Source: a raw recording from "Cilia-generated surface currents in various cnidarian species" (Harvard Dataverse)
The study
A survey of water movement along the body surface, and the possible part played by cilia, in many live cnidarians (corals, anemones, corallimorpharians, zoanthids, octocorals, hydrozoans, scyphozoans, cubozoans and a staurozoan), usually three specimens or colonies per species. No treatments or controls are recorded.

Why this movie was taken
It is the survey's recording of live Ectopleura crocea, a hydroid with tentacled polyps on stalks, from a video of specimens #1-3. A concentrated suspension of 63-75 µm fluorescent beads was applied to trace water movement; when is not recorded. It is magnified colour video under red fluorescence lighting. Beads are bright dots, clumps or clouds, and discs when out of focus. Neither cilia nor tissue has a recorded label or stain; tints depend on lighting. The excerpt covers 74.0 to 103.9 s of a 201 s video: 300 frames, 0.1001 s apart, one frame in three kept, shrunk 4.50x. Scale and orientation are unknown. Beads can also move through sinking, leftover flow or the animal's movements, and can stick in mucus; whole-view shifts or focus changes can come from the camera. The excerpt was not chosen for its content and may be uneventful.

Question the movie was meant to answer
Do beads near the polyps and stalks move in any consistent way relative to the body surface, and if so where and in which direction?

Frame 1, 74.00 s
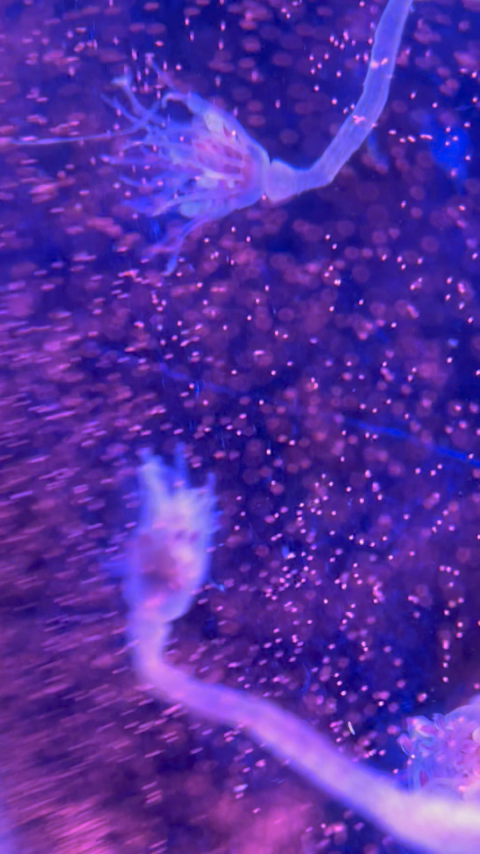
Ectopleura crocea is a colonial hydroid: each feeding polyp, or hydranth, sits on a stalk whose living tissue is sheathed in stiff chitinous perisarc, while the hydranth itself is naked epidermis [PMC3386928]. In this species a long aboral ring of tentacles and a shorter ring around the mouth catch prey with stinging cells, with clusters of reproductive gonophores between them. Muscle-like epithelial cells bend and close the tentacles, and ambient currents usually deliver the food. The beads test whether the polyp also moves water along its own surface, perhaps with cilia, which cannot be resolved here.

Two hydranths are in full view. The upper one holds its tentacles forward in a loose, half-open basket around its mouth region and gonophores. The lower one, defocused, looks more closed, though viewing angle could contribute. The lobed cluster beside the lower stalk is most likely a third hydranth with folded tentacles, since it carries ovoid, dense-cored bodies that look like gonophores.

One frame cannot show whether the water moves. Beads beyond the hydranths look like long parallel streaks while those nearer the stalk bases are points, but the stretching follows place in the view across tissue and open water alike, as off-axis lens distortion would. It should not be read as fast flow or as ciliary pumping.

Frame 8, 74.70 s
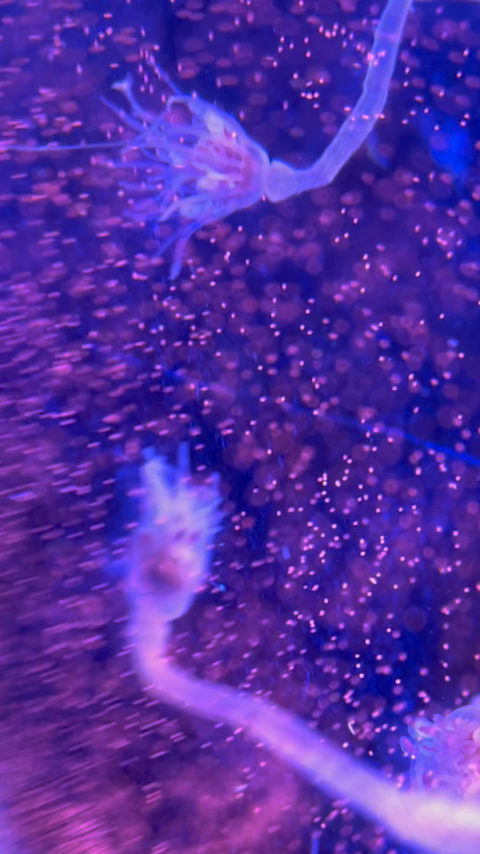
The water around the polyps is circulating, and faster than any polyp movement here could explain: neither hydranth contracts or makes a feeding stroke, and stalks and necks hold still. The upper hydranth's outer tentacles flex slightly, which could be weak muscle tone or passive bending, and stay open in a catching posture.

The flow runs in different directions in different places. Sharp beads cross the upper stalk toward the side the mouth faces, some covering roughly three stalk widths per second, and those just inside the stalk's bend continue the same way more slowly. In the open water between the polyps, beads instead travel toward the upper polyp's stalk at about one stalk width per second. Opposed streams on either side of one polyp, filling water far from any tissue, fit an eddy left by stirring or bead addition better than transport along a body surface. The beads cross the stalk rather than follow it, and the perisarc would probably prevent epithelial cilia from driving outside water there anyway. A few beads beside the lower hydranth do not move with the rest, so they are probably stuck to a surface, and the elongated beads beyond the hydranths hardly move at all.

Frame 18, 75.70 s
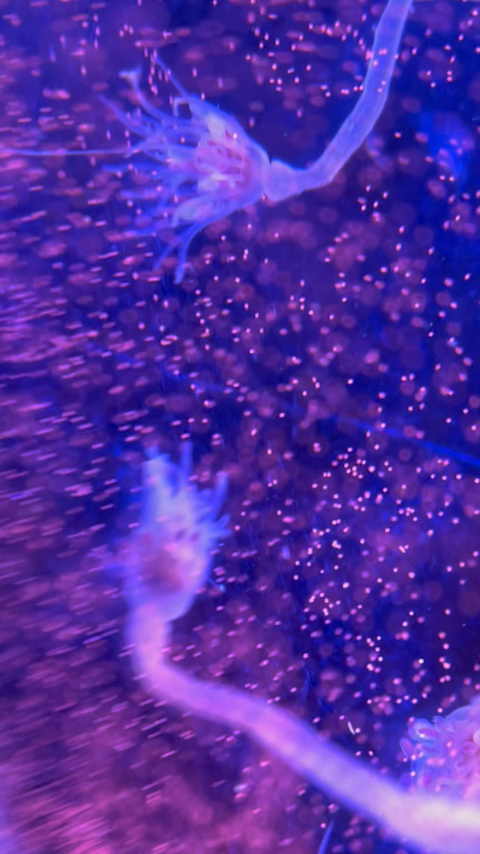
Both hydranths hold their feeding posture, with a slight opening of the tentacle crowns. In the upper polyp, outer tentacles on both sides tilt a little back from the mouth, and in the lower polyp those facing the open water gradually splay outward while necks and stalks stay put. Slow relaxation of the tentacles' epithelial muscle could do this, but the tips shift the way the nearby water is going, so a push from the flow is equally plausible. No tentacle sweeps water toward a mouth.

The eddy still dominates the water. Beads between the polyps, including a soft-focused group, travel toward the upper polyp's neck and stalk at about one stalk width per second, and beads over the open water beside the lower hydranth go the same way. A small sharp cluster beside the lower hydranth stays in place while these pass it, so it is stuck and says nothing about a slow water layer. On the mouth-facing side of the upper stalk, the stream seen at the start has already slowed sharply. A current that weakens within a second or two looks like leftover stirring. No consistent bead track follows tentacle or stalk surfaces, so ciliary transport remains undemonstrated.

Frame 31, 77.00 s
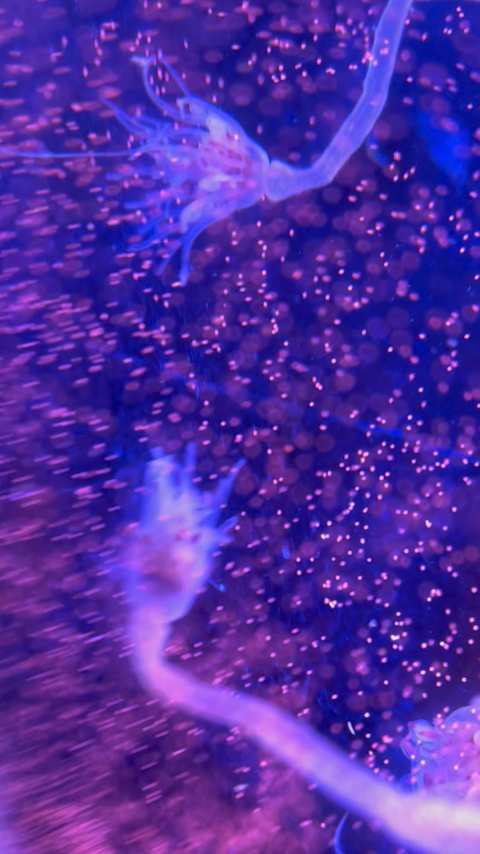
The lower hydranth keeps opening its crown: two tentacles facing the open water swing steadily outward, while a neighbour nearer the neck, the hydranth body and the stalk barely move. This unevenness makes local relaxation or bending by tentacle epithelial muscle somewhat more plausible, but flow could also deflect the most exposed tentacles. The upper hydranth's outer tentacles tilt back only slightly more. Neither polyp captures a bead or sweeps one toward its mouth.

The water is slowing around the lower polyp. Beads beside its open-water tentacles move at roughly half their starting speed, still toward the upper polyp's stalk, and pass the cluster beside the hydranth, which stays fixed. Along the outer side of the upper stalk the current remains strong, about one and a half stalk widths per second toward the stalk's base, and it is just as fast several stalk widths out in open water. Cilia would drive water fastest near the tissue, so this is bulk flow passing the stalk. A pale, soft-edged body rises from near the lower stalk at several times the beads' speed, then almost stops. It is probably a small swimmer.

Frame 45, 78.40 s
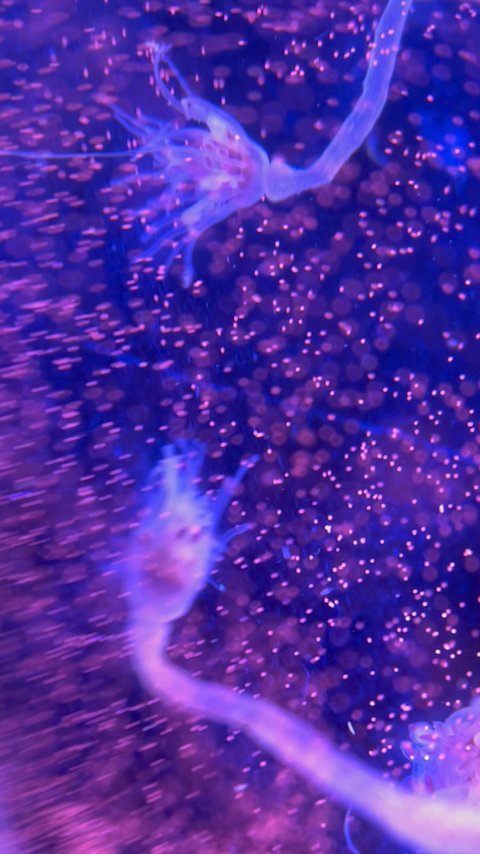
Both crowns go on opening although the water is weakening. The upper polyp's longest outer tentacles swing back from the mouth, and the lower polyp's forward and open-water tentacles lean the same way across the view, which is also the way nearby beads travel; the perisarc-stiffened stalks hold. Passive bending could explain the shared direction. However, the water beside the lower tentacles now moves at only about half its starting speed, and tentacles held over by a current should spring back as it fades, not lean farther. Slow relaxation or bending by tentacle epithelial muscle therefore probably contributes.

Between the polyps, one small bead group travels steadily toward the upper polyp's stalk side, while a neighbouring pair close to the upper polyp's tentacle tips hardly moves and is probably stuck or in still water. The current outside the upper stalk still runs toward the stalk base across a wide band of open water. No bead is captured or follows a tentacle or stalk, leaving ciliary transport unsupported; any thin surface current could be masked by the bulk flow.

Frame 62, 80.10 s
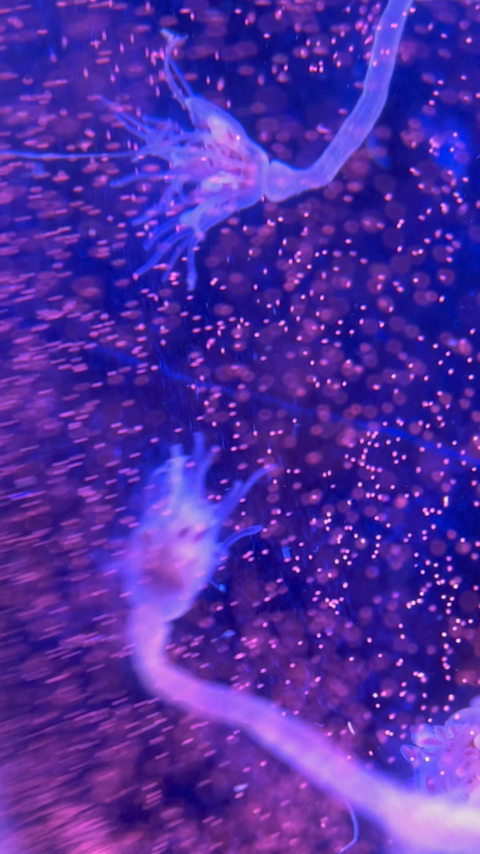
Both crowns are opening, and their tentacles are now spreading apart as well as leaning together. In the upper polyp, the longest outer tentacle swings farther back from the mouth, while the group on the opposite flank extends the other way, against the bead drift, and fans out. In the lower polyp, the two open-water tentacles move farther outward and the forward ones separate from one another. A uniform push would not readily produce this divergence, and the push itself is fading: beads beside the lower tentacles have slowed to about a quarter of their starting speed. Slow relaxation or bending by tentacle epithelial muscle is therefore the likelier main cause, restoring a wide catching posture as the disturbed water calms.

The opening is slow and the necks and stalks stay put, so the polyps are not driving the remaining current. Between the polyps beads still drift toward the upper stalk, and outside that stalk they still run toward its base. Beads stuck beside the lower hydranth do not move. No clear bead track follows a tentacle or stalk, leaving ciliary transport unsupported.

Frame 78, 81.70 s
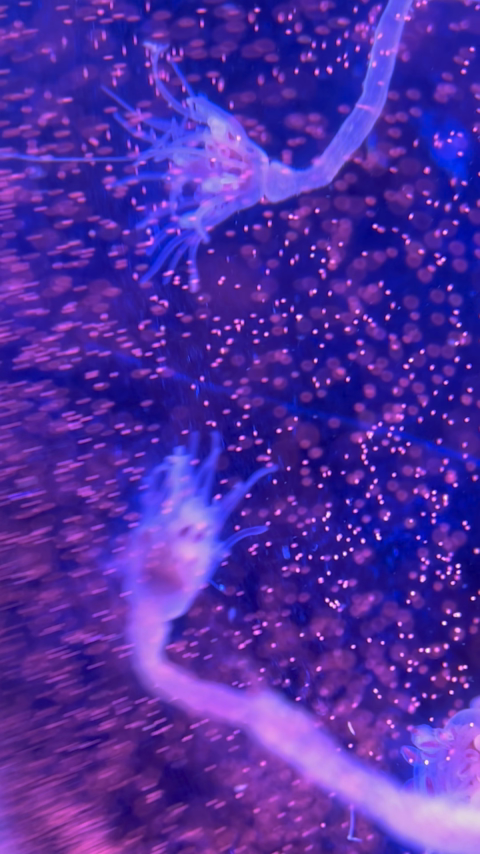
The upper hydranth flicks one tentacle. Its longest outer tentacle, which had been swinging back, reverses between 80.1 and 80.5 s: the tip travels nearly one stalk width toward the mouth side and the shaft arches, then it recovers slightly, while the neck, the stalk and most neighbouring tentacles move little. The tip moves about ten times faster than the beads beside it, and against them, so the tentacle's own epithelial muscle almost certainly made the bend. No bead is visibly carried to the mouth. In the lower hydranth, the forward tentacles change little.

An elongated pale body with a brighter front end appears from below the base of the lower stalk at about 80.4 s. Its rear end stays at the stalk while its front moves toward the hydranth side, and by 81.6 s it lies against the stalk, making part of it look swollen. Being fixed at one end while the other swings over is unlike drifting plankton or a peristaltic bulge; it is probably a small animal clinging to the colony, although defocus hides its details. The water between the polyps keeps slowing, so its path is not evidence of ciliary transport along the perisarc.

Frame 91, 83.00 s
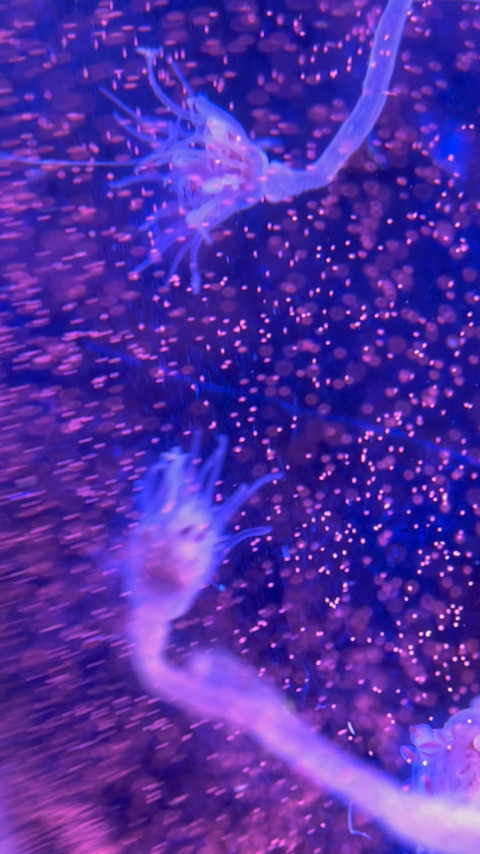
The body lying on the lower stalk moves again, in the manner of a clinging animal. It first rests as a broad swelling part-way along the stalk, then at 82.8–83.0 s its front end lifts off on the open-water side and stretches toward the hydranth, with dark water visible beneath it. The stalk's course does not change, and a perisarc-clad stalk could not swell and detach an outline like this, so no living tissue of the hydroid is bulging. Resting, then reaching forward from a fixed rear, suggests it is working its way along the stalk.

The polyps change little. The upper hydranth holds its fan on the flank facing the other polyp, with one short tentacle standing clear beside it, and its longest tentacle keeps most of its new bend, probably through local muscle tone. The lower hydranth's forward and open-water tentacles lean only slightly farther, although the water beside them has nearly stopped.

The tight bead cluster beside the lower hydranth stays in place, as stuck beads would. No bead tracks along either polyp's surface, so ciliary transport remains unsupported.

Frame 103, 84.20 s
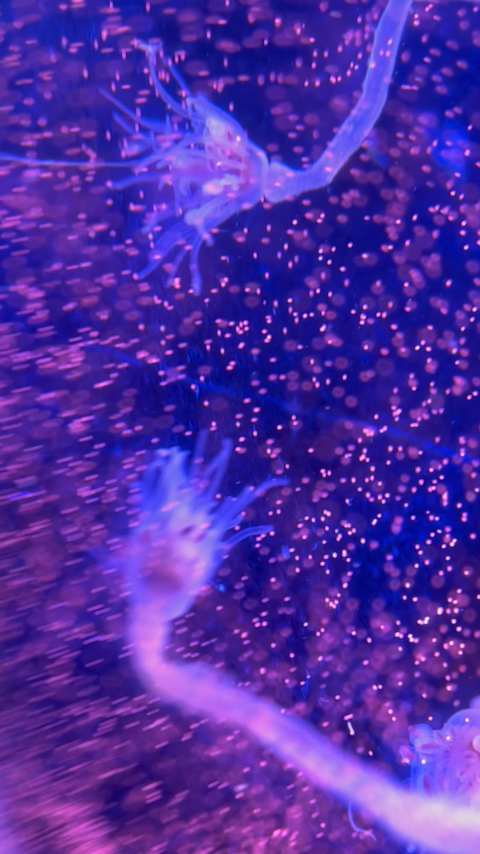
The clinging body completes a step up the lower stalk. Its front end reaches the bend below the neck by about 83.2 s, it flattens against the stalk within another 0.4 s, and the stalk then looks slightly thicker just below the bend where the body rests. A swelling of living tissue would be restrained by the stiff perisarc and would not lift, reach and settle farther along; an animal moving hand over hand would.

Both hydranths otherwise hold open catching postures. The upper polyp keeps its fan, and the lower polyp's upper open-water tentacle leans only slightly farther outward, so epithelial muscle is probably maintaining posture with little active bending.

The stirred water between the polyps has now almost come to rest, at about a tenth of its starting speed or less, while a current toward the stalk base persists outside the upper stalk. The bead cluster beside the lower hydranth keeps its place and arrangement, so it is probably stuck to a surface such as the tank wall. With background flow this weak, a steady surface current should be easier to see, yet no bead follows the polyp surface.

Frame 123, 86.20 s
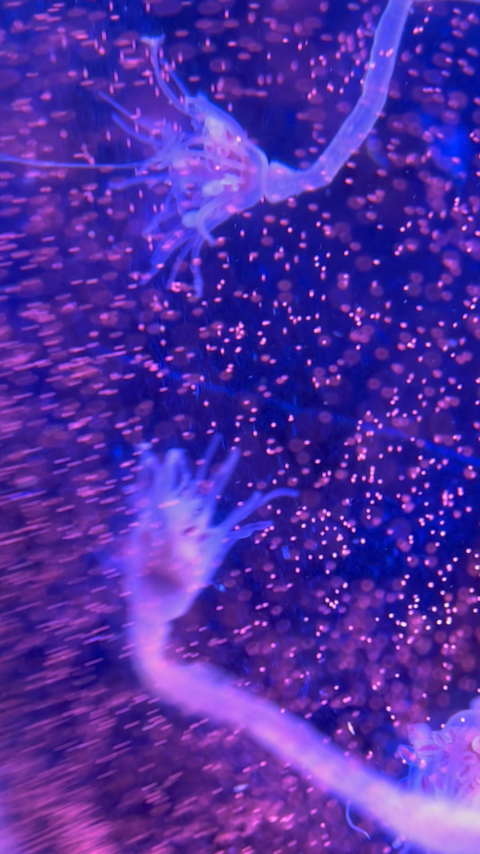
The bulk water reverses. At about 85 s the beads between the polyps, which had drifted toward the upper stalk since the start, stop and begin drifting the opposite way, very slowly. No polyp makes a stroke at that moment, and ciliary beating would not be expected to fade and turn round across open water, so this looks like a decaying, sloshing eddy. Beads near the third hydranth's cluster still creep toward the upper polyp, so the turn is not simultaneous everywhere.

The lower hydranth goes on adjusting its crown. Its upper open-water tentacle swings outward and arches back at the tip, while the neighbour nearer the neck holds or lifts slightly, so the two draw closer. With almost no current beside them, local epithelial muscle tone is the likelier cause. The upper polyp keeps its fan.

A pale, elongated body appears beside that fan and moves obliquely away from the crown, leaving view in about a second. It travels many times faster than the beads around it, so it is probably a swimming animal, not debris carried by the water. The nearby tentacles show no grasp or recoil. No bead tracks tissue, so ciliary transport remains unsupported.

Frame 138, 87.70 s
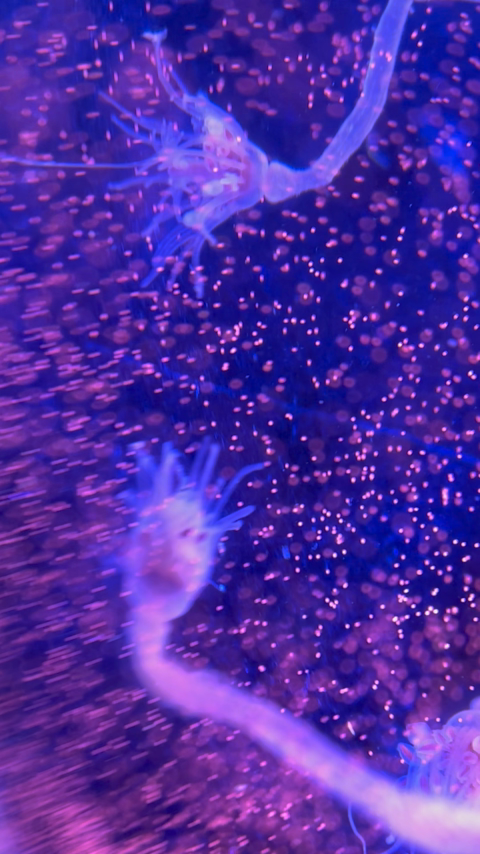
The lower hydranth reverses its opening and partly closes one side of its crown, the clearest evidence so far of muscle acting in this polyp. Its two open-water tentacles hold until about 86.7 s. The upper one then swings toward the mouth axis, its neighbour follows slightly later, and both slow by about 87.4 s. The forward tentacles become more upright, and the hydranth body shifts slightly while its neck and stalk hold. The upper tip moves at about one stalk width per second, several times faster than the beads beside it, so oral-side contraction of tentacle epithelial muscle is much likelier than a push from the water. In related *Tubularia* hydroids, pacemakers trigger coordinated tentacle flexions; whether that, touch or the turning current prompted this one is unknown. No bead is visibly delivered to the mouth.

The upper hydranth keeps its posture until 87.7 s. Outside its stalk, the current that had run toward the stalk base dies away and by about 87 s begins to turn toward the hydranth. Water both close to that stalk and well away from it turns together, so a bulk reversal explains it and surface cilia do not. The stuck bead cluster beside the lower hydranth stays in place.

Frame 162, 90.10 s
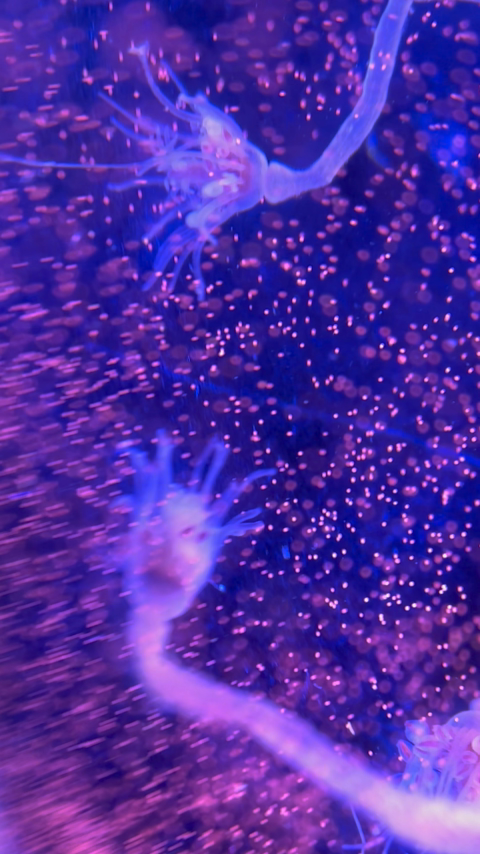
The two polyps make opposite, small posture changes. The upper hydranth's longest outer tentacle flicks its tip nearly one stalk width toward the mouth side between 87.7 and 88.1 s, then eases part of the way back while its neck and most neighbours barely move. This repeats the one-tentacle bend of 80.1–80.5 s at almost the same speed, about ten times that of the water beside it, so local contraction of its epithelial muscle is the likely cause.

The lower hydranth slowly reverses its partial closure. Its open-water tentacles ease outward, the lower bunch separates into distinct tips, and the forward group spreads. That probably reflects muscle relaxation, and it restores catching area. The cluster beside the lower stalk shows its long tentacles hanging beside the ovoid gonophores, confirming a third hydranth.

The reversed current strengthens. Beads outside the upper stalk now move toward the hydranth, and those between the polyps drift away from the upper stalk, past the stuck cluster. Near the stalk the beads run roughly parallel to it, but so do beads several stalk widths away, and all ran the other way seconds earlier. That is bulk flow, and ciliary transport remains unsupported.

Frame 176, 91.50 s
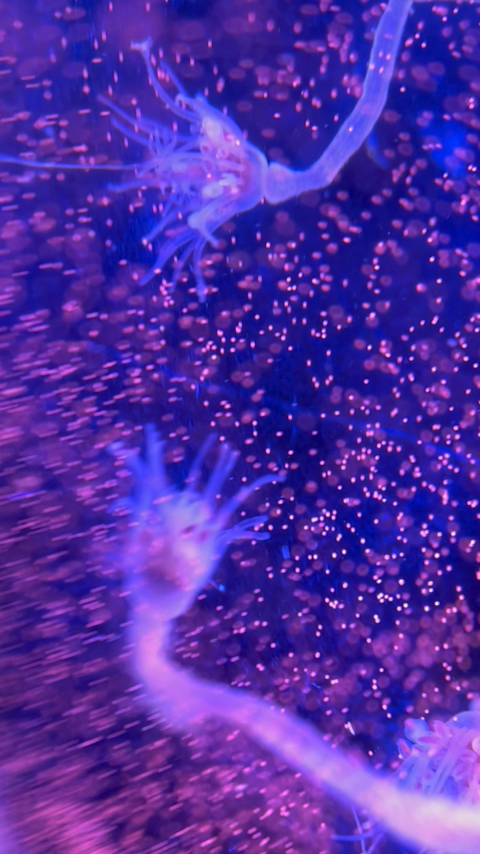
The lower hydranth continues reopening its crown, now on both sides. The forward tentacles lean toward the flank facing away from the open water, and a tip there stands more clear of the body. Meanwhile the open-water tentacle and the small group below it ease outward and down the other way. The forward group now leans with the reversed drift, so the water could help there, but the open-water tentacles move against it; relaxing oral-side muscle is probably the main cause. The upper hydranth recovers slowly from its tentacle bend. The third hydranth also begins to open, its long tentacles lifting away from the lower stalk and separating.

The clinging body has passed round to the outer side of the lower stalk's bend, where it appears from about 90.3 s as a soft swelling that shifts a short way toward the stalk base, while the stalk's course stays fixed. It is not tissue swelling inside the perisarc, and its movement is not surface transport.

Outside the upper stalk the current toward the hydranth keeps strengthening, equally near to and far from the stalk. Nothing follows tissue alone, leaving ciliary transport unsupported.

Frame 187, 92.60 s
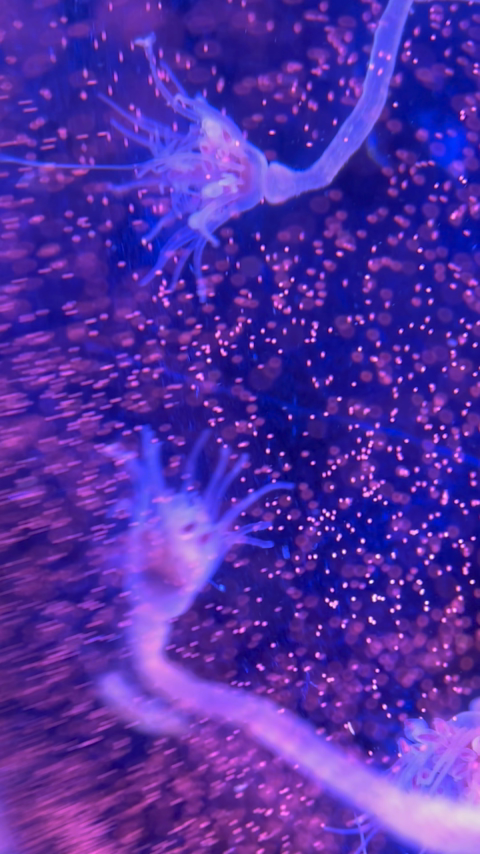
The soft swelling on the outer side of the lower stalk's bend proves to be a separate body. It stays merged with the stalk's outline until about 92.4 s, then within 0.2 s it stands clear as a pale, elongated shape with dark water between the two, its rear end still at the stalk. The stalk keeps its course and shows a smooth edge, so no tissue swelled inside the perisarc. The sudden unfolding fits the clinging animal rearing up from its hold, although defocus prevents identification. The hydranth above it does not recoil.

The lower hydranth slowly continues to open: its open-water tentacles ease outward and down, against the weak drift beside them, while the forward group leans slightly the other way, consistent with continuing muscle relaxation. The third hydranth's tentacles swing farther out from the lower stalk, so its crown is opening too. The upper hydranth essentially holds its posture.

The reversed drift continues between the polyps and outside the upper stalk. It fills the open water and does not hug any surface, leaving ciliary transport unsupported.

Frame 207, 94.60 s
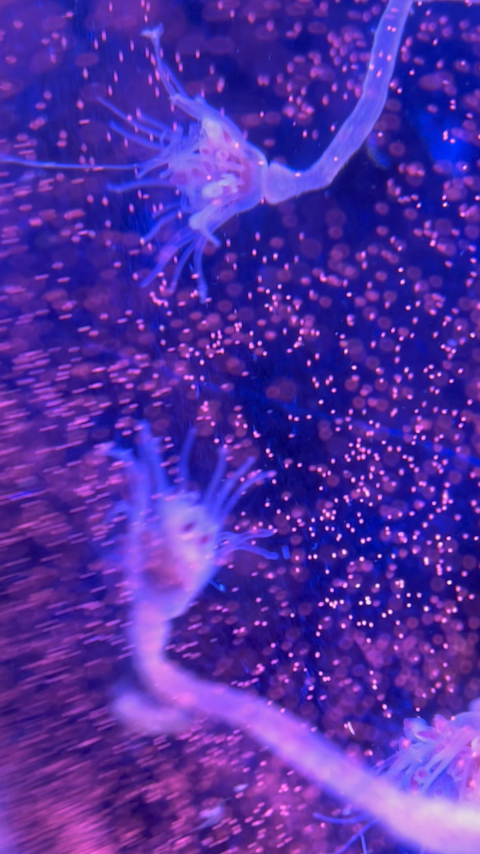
The lower hydranth splits its crown adjustment. Its upper open-water tentacle, which had been easing outward, turns back toward the mouth axis, mostly between 92.6 and 93.3 s, and then holds beside its forward neighbours. The small group just below continues outward and down, while the body and neck stay still. The tip moves about four times faster than the beads beside it, and its neighbours go the other way, so local contraction of that tentacle's epithelial muscle is the likely cause. This is weaker than the partial closure at 87.70 s, and no bead is carried to the mouth. The upper hydranth holds its posture, and the third hydranth's tentacles keep spreading away from the lower stalk.

The clinging body beside the lower stalk's bend stays there for the full two seconds; its free end slowly draws in toward the stalk base while its other end overlaps the stalk. Holding one contact point in moving water fits an animal gripping the perisarc.

The current outside the upper stalk runs toward the hydranth at over half a stalk width per second, across a band several stalk widths deep. It is still bulk flow, so ciliary transport remains unsupported.

